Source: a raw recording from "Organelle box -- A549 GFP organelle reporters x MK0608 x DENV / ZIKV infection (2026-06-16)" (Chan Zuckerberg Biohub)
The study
Live human lung adenocarcinoma A549 cells carry one GFP organelle marker and one mCherry virus reporter. They are left uninfected or infected with the matching virus (dengue or Zika), with MK-0608, a chemical inhibitor of viral genome replication, or DMSO vehicle.

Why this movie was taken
It is one of 16 fields from well D2 (dengue virus plus 30 µM MK-0608), in a collection comparing infection and drug arms; fields of one well may overlap and are not independent replicates. Top left: GFP-TOMM20, mitochondrial outer membrane (maximum projection, perhaps not the cells' whole depth). Top right: label-free phase, one plane. Bottom left: mCherry pAL40, dengue infection sensor. Bottom right: merge, GFP green, mCherry magenta. From general knowledge, not the record, such sensors are anchored in the endoplasmic reticulum and enter the nucleus if the viral protease cuts them. Spinning-disk confocal; 0.353 µm per pixel; four frames, at 0, 6, 12 and 18 h after the first. Filming began a few hours after virus addition; exact delay and dose are not given. Cells can move, divide or detach unseen between frames. Fixed contrast, gamma 0.7; bright parts can saturate. No bleaching, drift or focus correction.

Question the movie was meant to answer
With dengue virus and MK-0608 present, do sensor distribution, mitochondria and cells change over 18 h, and if so how?

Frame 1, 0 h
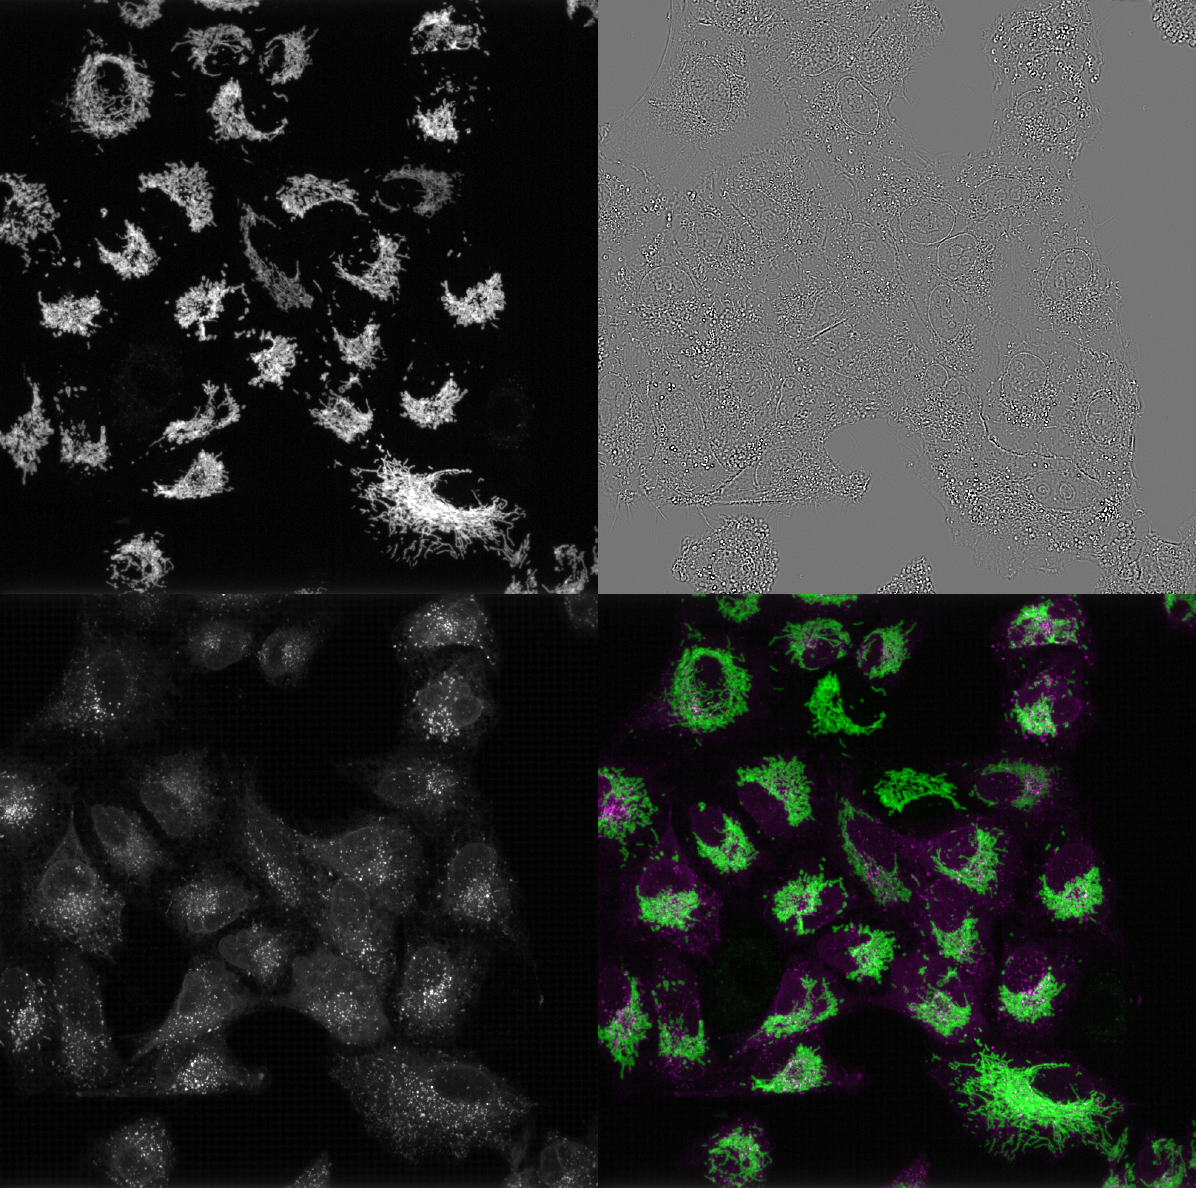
These A549 cells, a lung epithelial cancer line, have met dengue virus while MK-0608, a nucleoside inhibitor of the viral polymerase, is present. Dengue normally translates its RNA at the ER, where its NS2B-NS3 protease frees the viral proteins, and then copies its genome on remodelled ER membranes. MK-0608 should block the copying, so incoming RNA might still yield a little protease, but amplification should fail. The sensor reports protease activity: intact, it should stay on the ER; cut, its mCherry should collect in nuclei.

At this first time point, no nucleus clearly outshines its cytoplasm. The sensor forms a faint cytoplasmic haze, outlines some nuclei and gathers in bright, mostly perinuclear puncta, perhaps lysosomes holding acid-resistant mCherry. That fits little or no cleavage, but hours after virus addition it cannot separate drug action from early or absent infection.

GFP-TOMM20 shows mitochondria packed beside the nucleus, often as a one-sided cap, with short pieces scattered outward; one large, spread cell has long, branching tubules. A few cells carry little marker, so brightness partly reflects expression. Most cells are flat, attached and in contact with neighbours, with nuclei and nucleoli visible in phase, so they show no obvious widespread death.

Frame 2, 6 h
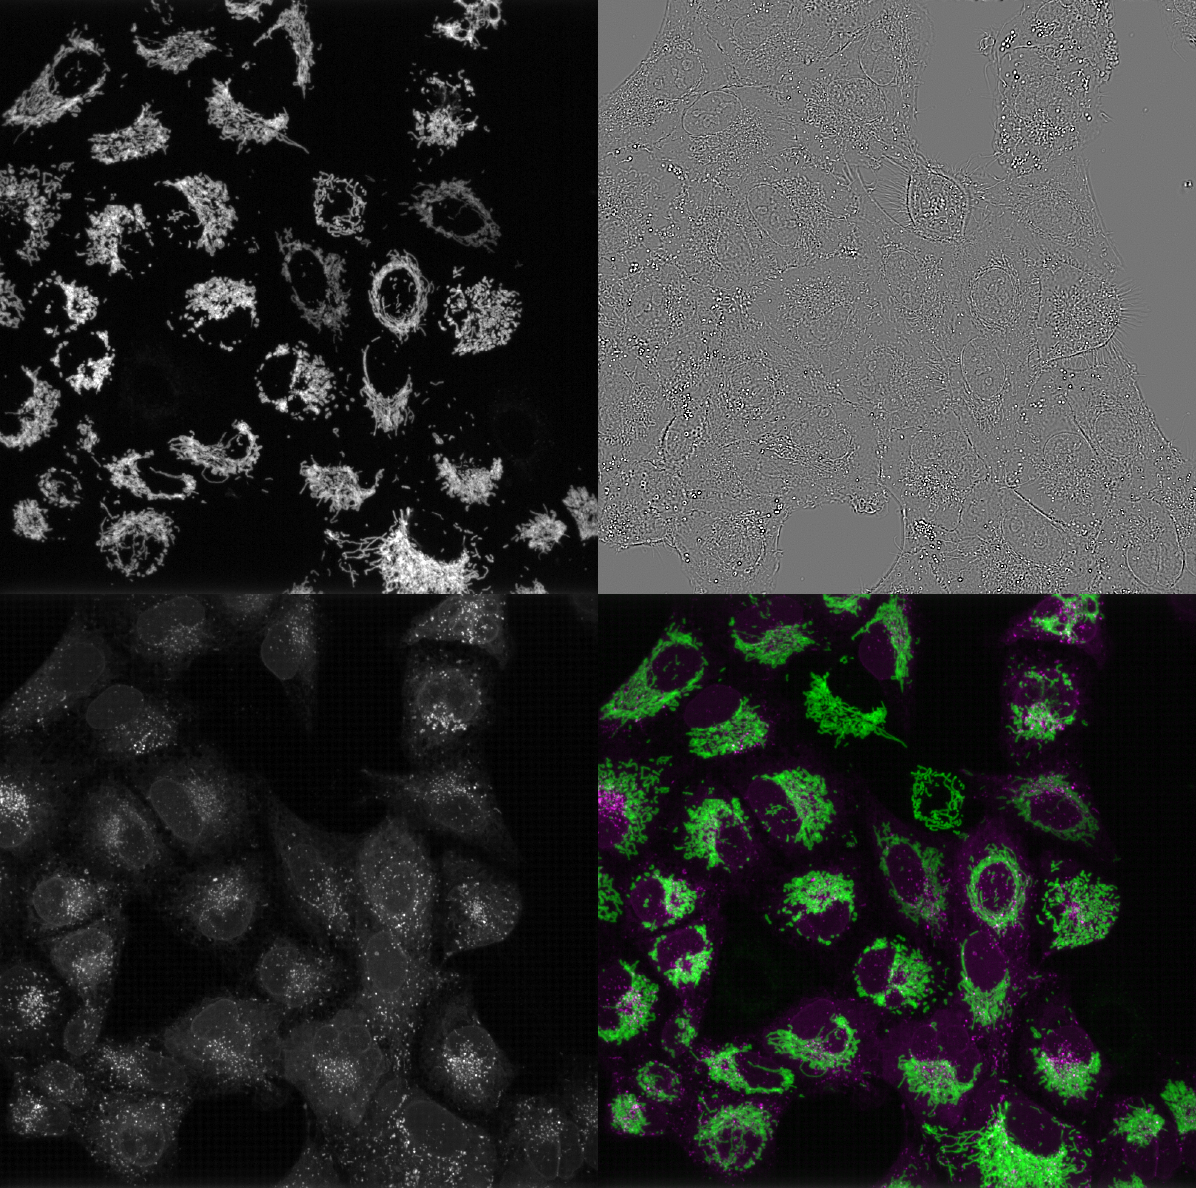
The cells are still behaving like a live, motile epithelium: neighbours have shifted in different directions and spread into bare ground, so this is migration rather than stage drift. Two small adjacent cells now lie where one larger cell lay at the left, probably after an unseen division. A cell with almost no sensor has rounded up on retraction fibres; the field still holds only two such sensor-poor, GFP-TOMM20-bright cells, as at 0 h, so it is probably entering mitosis rather than leaving it.

Mitochondria have loosened from one-sided caps into rings around several nuclei. One cell has long concentric tubules, while its neighbour, pulling in its edge on retraction fibres, holds scattered short pieces. Such mixed responses fit migration, cell-cycle state and contraction better than one virus-driven change.

The sensor shows no clear step toward cleavage. It keeps its cytoplasmic haze and perinuclear puncta, and although several nuclei look like smooth, faint ovals, nuclear brightness is on average the same as at 0 h and close to that of cytoplasm, as it also is in uninfected fields. In a vehicle-treated infected field, many nuclei already outshine their cytoplasm by now. That difference fits MK-0608 holding back viral protein production, but one field of one well cannot prove it.

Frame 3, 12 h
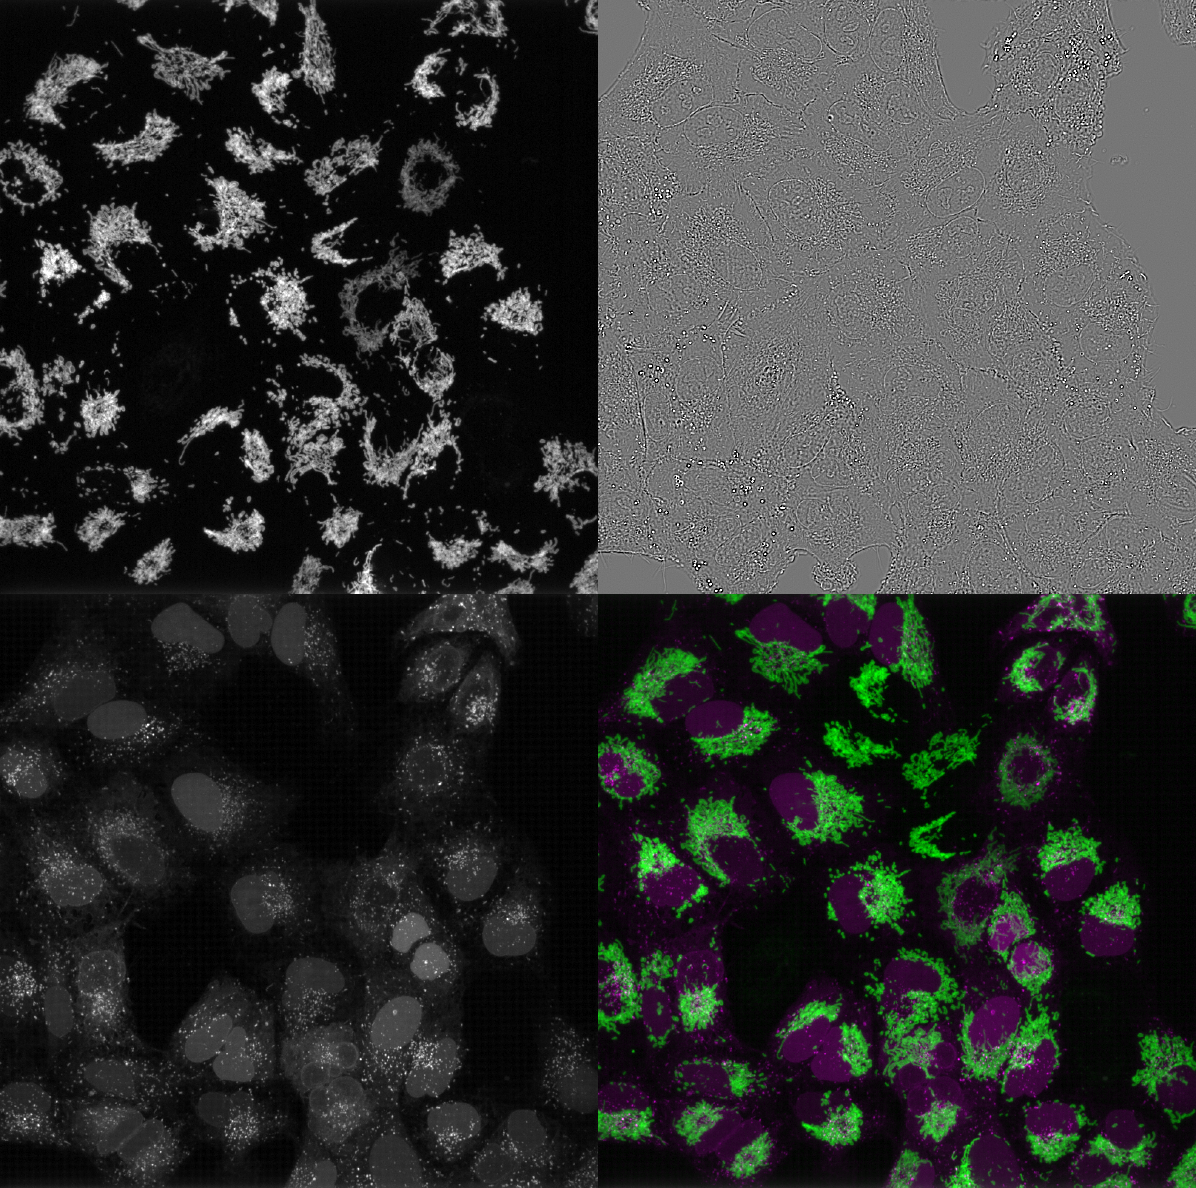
Viral protease has probably become active in many of these cells: the sensor now fills smooth nuclei, mostly oval but a few already notched or kidney-shaped, that clearly outshine their cytoplasm, as expected when mCherry is cut from its ER anchor and imported. Typical nuclear brightness is about 1.5 times that at 6 h, and roughly two-thirds of measured nuclei are at least twice as bright as their surroundings. Uninfected fields, with or without drug, never show this, so the change depends on virus. The response is uneven. Some nuclei remain dim, including one inside a pale mitochondrial ring at the right, and perinuclear puncta persist.

In a vehicle-treated infected field almost every measured nucleus is strongly filled by this time, and the present picture resembles that field about 6 h earlier. MK-0608 therefore probably slows amplification without stopping it, although product from incoming RNA may contribute.

The cells keep spreading and probably dividing. Two small cells with bright, rounded nuclei lie near the former concentric-tubule cell, probably its daughters; their nuclei have less than half the usual area and may concentrate the cut sensor. The two sensor-poor cells have become four, as if each had divided. Mitochondria form mostly one-sided caps again, mixing tubules and short pieces even beside bright nuclei, so cleavage brings no uniform fragmentation or obvious death.

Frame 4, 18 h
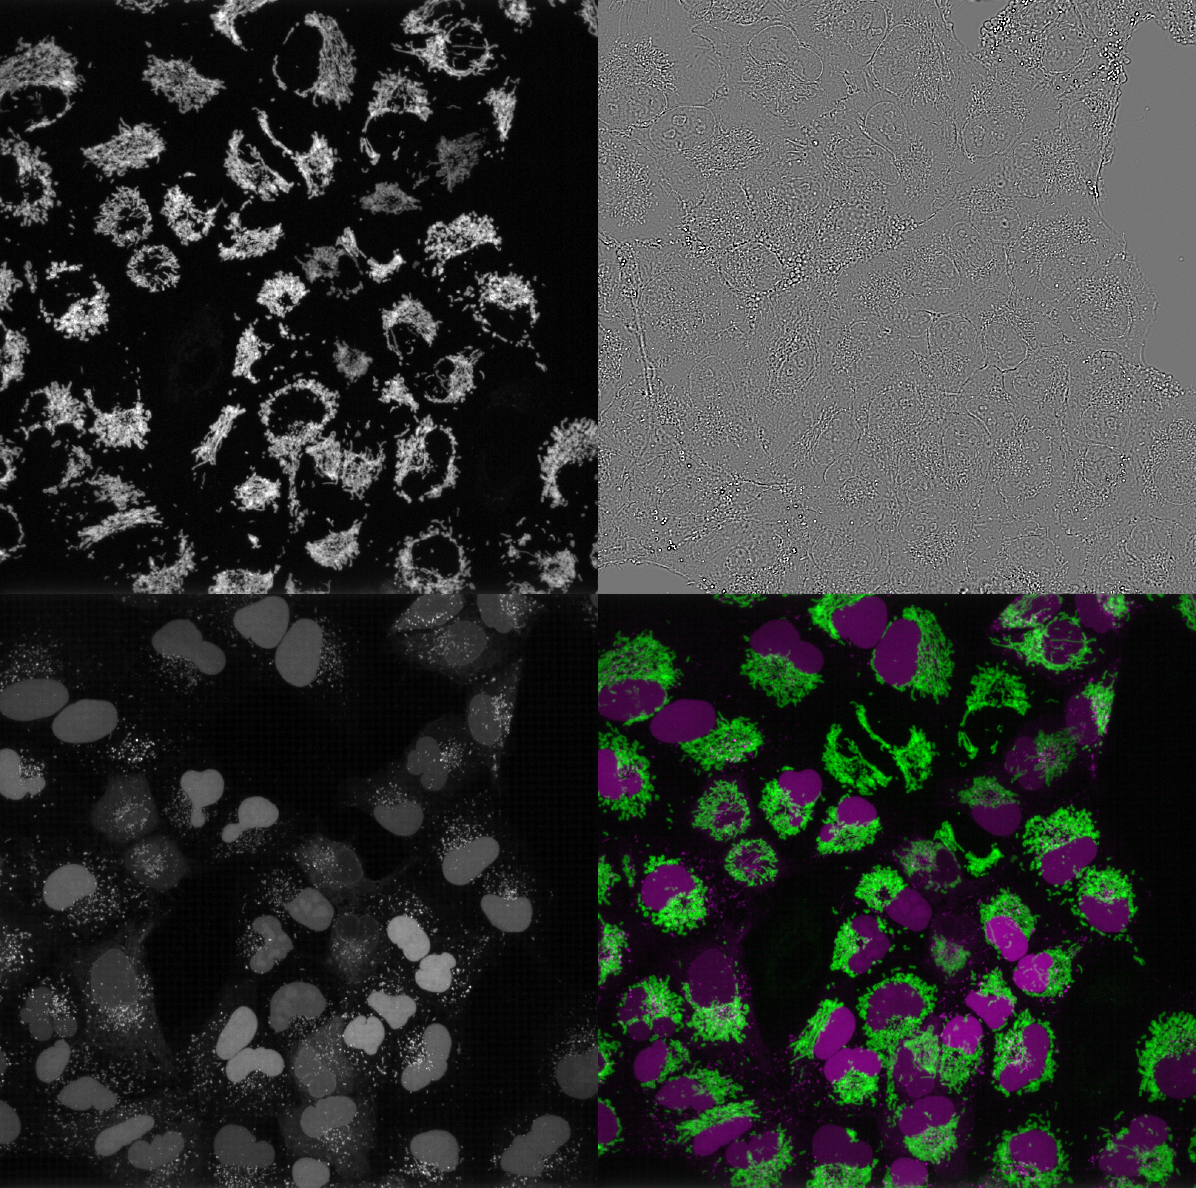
Cleavage of the sensor has gone further: most nuclei now clearly outshine their cytoplasm, their typical brightness has about doubled since 12 h, and the cytoplasmic haze has thinned around many, as if the ER-bound pool were being converted into nuclear mCherry. The vehicle-treated infected field had reached a similar state by 12 h, while uninfected fields still show none, so with MK-0608 protease activity seems delayed by roughly 6 h rather than prevented. Incomplete inhibition is the likeliest reading, although stable product from early protease also accumulates, and the wells differ in cell density.

Two small, compact neighbours with mitochondrial rings are exceptions: an even haze fills each whole cell and the nucleus hardly stands out. They may be weakly infected, or newly divided, with cut mCherry released at mitosis and not yet taken back into the nucleus.

More nuclei are now kidney-shaped or lobed than at 12 h, often with mitochondria and puncta beside the indentation; one cell had a many-lobed nucleus from the start. In other flavivirus infections replication membranes gather beside the nucleus (PMC10754076), in A549 cells sometimes on one side within a vimentin cage (PMC13288479). Such a mass could dent it, but crowding or faulty division could do the same.

The probable daughter pair persists with larger, brighter nuclei. Mitochondria remain mixed caps, rings and tubules, and cells stay attached, so strong cleavage still brings neither uniform fragmentation nor obvious death.

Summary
In these A549 cells, dengue RNA is translated at the ER into a polyprotein that includes the NS2B-NS3 protease, and cutting the ER-anchored sensor should send mCherry to the nucleus. MK-0608 should block genome copying, but not translation of incoming RNA. At 0 and 6 h the sensor formed a cytoplasmic haze with perinuclear puncta, and nuclei were about as bright as cytoplasm, as in uninfected fields. By 12 h many nuclei were clearly brighter, and by 18 h most were, at about three times their 6 h level, while the haze had thinned around many: probably continuing protease activity, plus build-up of stable cut product. A few cells kept dim nuclei. Meanwhile cells migrated, probably divided and filled bare ground. Mitochondria shifted among caps, rings, tubules and short pieces, without a uniform change even beside bright nuclei. Notched nuclei appeared at 12 h and indented or lobed ones were common by 18 h. Most cells stayed attached, so the system was still living and proliferating despite probable viral protease activity.

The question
This movie answers the descriptive question; control fields help with the cause. Sensor distribution changed clearly: 0 and 6 h show no nuclear accumulation beyond that of uninfected cells, 12 h shows it in many cells and 18 h in most. Uninfected fields, with vehicle or drug, never show it, so it depends on virus. A vehicle-treated infected field brightens about 6 h earlier, so MK-0608 probably slowed the infection without stopping protease production. The related reported half-effective doses of 5–15 µM against several flaviviruses (PMC4862633) make partial inhibition at 30 µM plausible, though in other cells and assays. Mitochondria were rearranged cell by cell between all frames, and the share in small pieces stayed flat and similar in every arm. Cells moved, became more crowded and showed no widespread death. Only one well per arm was compared and the vehicle field began denser, so independent wells and viral RNA measurements are still needed.

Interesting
1. Lobed or narrow-necked nuclei at 18 h include two neighbours with similarly odd shapes. The vehicle-treated infected field has many strongly lobed nuclei from 12 h, so the drug is not required; uninfected fields have some, but their faint outlines make counting unfair, and one cell here was many-lobed at 0 h. Perinuclear viral membranes, cytoskeletal forces or faulty division could deform nuclei. The shapes are clear, the cause uncertain. Test: image chromatin, lamin and tubulin every few minutes in infected and uninfected cells.

2. Adjacent, probable sister cells often match in nuclear sensor level: a bright pair at 12 and 18 h, a pair with evenly spread sensor at 18 h. Daughters may inherit infection state and cut sensor, although shared sensor expression could explain this, and the evenly filled pair may simply have just divided. Moderately sure of the pattern, unsure of kinship. Test: track lineages and stain for NS3 and double-stranded RNA.

3. A few cells bright in GFP-TOMM20 have almost no sensor in any frame: two at 0 and 6 h, four at 12 and 18 h, beside one another. One division each is the simplest explanation, with sensor loss inherited rather than newly caused by infection; an uninfected field also has sensor-poor cells. Their infection is invisible, so dark nuclei need not mean uninfected. Fairly sure of the count, less of the lineage. Test: stain viral antigen and sequence the reporter locus.

